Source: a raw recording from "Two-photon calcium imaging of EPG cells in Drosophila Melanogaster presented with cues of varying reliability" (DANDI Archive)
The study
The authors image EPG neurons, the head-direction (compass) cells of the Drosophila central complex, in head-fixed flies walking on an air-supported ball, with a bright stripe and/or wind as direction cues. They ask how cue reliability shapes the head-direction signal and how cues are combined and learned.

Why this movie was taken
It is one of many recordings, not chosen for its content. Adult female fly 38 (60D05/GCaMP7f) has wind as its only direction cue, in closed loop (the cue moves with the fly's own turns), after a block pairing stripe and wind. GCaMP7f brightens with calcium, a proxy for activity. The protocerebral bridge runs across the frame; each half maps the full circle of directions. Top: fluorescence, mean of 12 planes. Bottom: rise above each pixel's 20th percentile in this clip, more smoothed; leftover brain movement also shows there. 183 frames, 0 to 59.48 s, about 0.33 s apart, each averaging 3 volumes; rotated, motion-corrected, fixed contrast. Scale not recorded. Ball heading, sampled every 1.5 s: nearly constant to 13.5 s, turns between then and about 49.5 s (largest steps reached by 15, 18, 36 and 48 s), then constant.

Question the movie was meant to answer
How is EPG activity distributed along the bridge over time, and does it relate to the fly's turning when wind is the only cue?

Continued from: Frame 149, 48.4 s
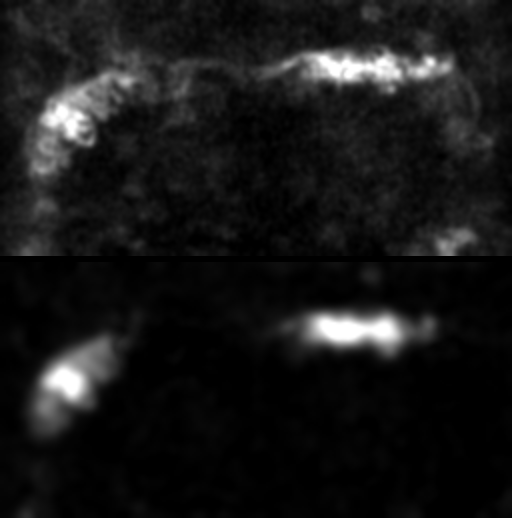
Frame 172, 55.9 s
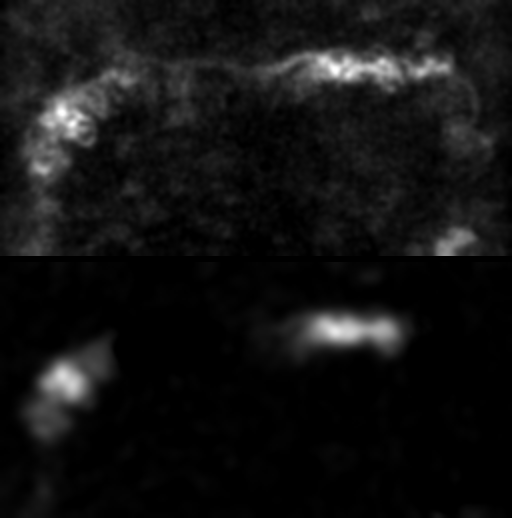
The compass holds its new heading for more than seven seconds while its activity runs down. Both copies of the bump keep their peaks in the same glomeruli, with no return toward the medial arc, as EPG calcium at the peaks falls by about a quarter, more steeply up to about 53 s. The partner's outer end fades to almost nothing by about 53 s, and the first half's midline-side flank dims too. These are corresponding trailing edges, so the bump narrows slightly, its centre edging on by some 10° without a clear rotation.

The ball heading is constant within a degree from 48 s (223°, then 222°), so excitatory drive probably falls as the fly stops turning and perhaps walking, while recurrent excitation and steady wind input could both keep the bump in place. GCaMP7f decay is too fast to explain the whole decline. Bleaching is unlikely to explain it, since an inactive lateral glomerulus is no dimmer than early in the recording. The two earlier holds each ended in a partial return when the fly turned back. With no turn back here, the bump stays, so the ring does not relax toward the medial arc by itself.

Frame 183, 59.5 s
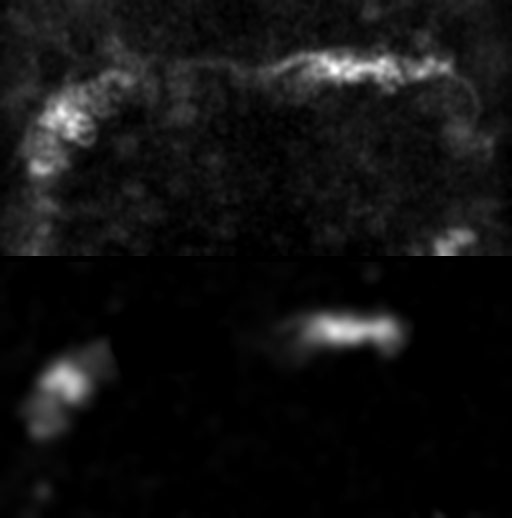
The compass keeps the same heading, and the run-down of its activity has nearly levelled off. Both copies of the bump stay in the same glomeruli, with EPG calcium falling only slightly and no larger than the small fluctuations at the peaks. The faint changes at the bump edges are not matched between the two halves, so they do not indicate rotation.

The bump has now held for about eleven seconds with an essentially constant ball heading. A plateau this much longer than GCaMP7f decay requires continuing EPG activity, probably maintained by recurrent excitation at a lower level of drive, with steady wind input possibly helping to pin it. Without a change in wind during this hold, the two cannot be separated.

Across the movie, the bump rotates when the ball turns, in the same sense, and holds when it stops. From 18 s onward it moves about as far as the ball, but before that it fell short of the turn by more than a glomerulus and kept the new alignment. The compass therefore follows turning in this wind-only block, but PEN-driven integration could explain this without any wind anchor.

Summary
EPG neurons carry the compass as one bump of activity, copied in both bridge halves. In ring-attractor models, local excitation and broad inhibition sustain the bump and PEN turn input rotates it. Wind-sensitive ring neurons (ER1 and some ER3a) are thought to tether it to wind direction [PMC9477501]. Here GCaMP7f calcium stayed in a few neighbouring glomeruli per half, and both copies shifted the same way along the bridge, about 22° apart on average, as the known wedge offset predicts.

From 0 to 12.4 s the bump held its place and weakened. It strengthened from 12.7 s, made small swings, then rotated fast at about 17.3-18.6 s. It returned partway as the fly turned back, swung within a broad arc (24-31 s), and by 34.0 s was compact again near its starting glomeruli. A second fast rotation (34.6-35.9 s) was followed by a roughly two-second hold and a slow return to a broad arc (42.2 s), again during a turn back. After further small swings, a third rotation (46.4-47.7 s) brought it to similar lateral glomeruli. It stayed there to 59.5 s, weakening and then levelling off.

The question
The movie answers most of this. Distribution is clear: one bump with two copies, compact at 0.0, 34.0 and 59.5 s and broad at 17.6 and 42.2 s. Part of the breadth during fast rotation is probably GCaMP7f wake; at 42.2 s that is not a full explanation.

The bump follows the fly's turning. From 18 s on, its position and the ball heading agree closely (correlation 0.97, gain about 1.1), in the same direction for brisk turns and gentle returns, with a lag too short to resolve at 1.5 s sampling. The exception is the start. Between 13.5 and 18 s the ball turned 214° while the bump moved about 140°, and its offset from the ball fell from about 130° to about 60° and stayed near there. The bump can therefore slip. Wind cannot be separated from self-motion, because both change with each turn.

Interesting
1. The bump slips by about 75° during the first turns after a long stop, then keeps its new alignment for 40 s. The ring may have under-integrated while its activity was low, or wind may have re-anchored it. I am confident of the slip and unsure of the cause. Compare offsets before and after stops across trials, and rotate the wind while the fly stands still.

2. Bump strength falls during constant heading and is higher around turns, yet position persists. The summed rise correlates with turning speed here (rank correlation about 0.5) and more strongly in three other clips (0.7-0.8), including one from this fly before pairing in which the bump almost vanished during a long stop. Bleaching looks minor, since an inactive glomerulus does not dim. Drive may track movement separately from the stored heading. I am fairly sure of the association, but walking speed is unknown. Regress amplitude on walking and turning speed, with wind on and off.

3. All three fast rotations go one way and the returns are slower, and so are the fly's turns: 73-163° per 1.5 s one way, at most 30° the other. Asymmetric turning is enough to explain the pattern, so no asymmetric integration is needed. My confidence is moderate, because no brisk turn in the other direction occurs here. Find such turns in other trials and compare gain by direction.

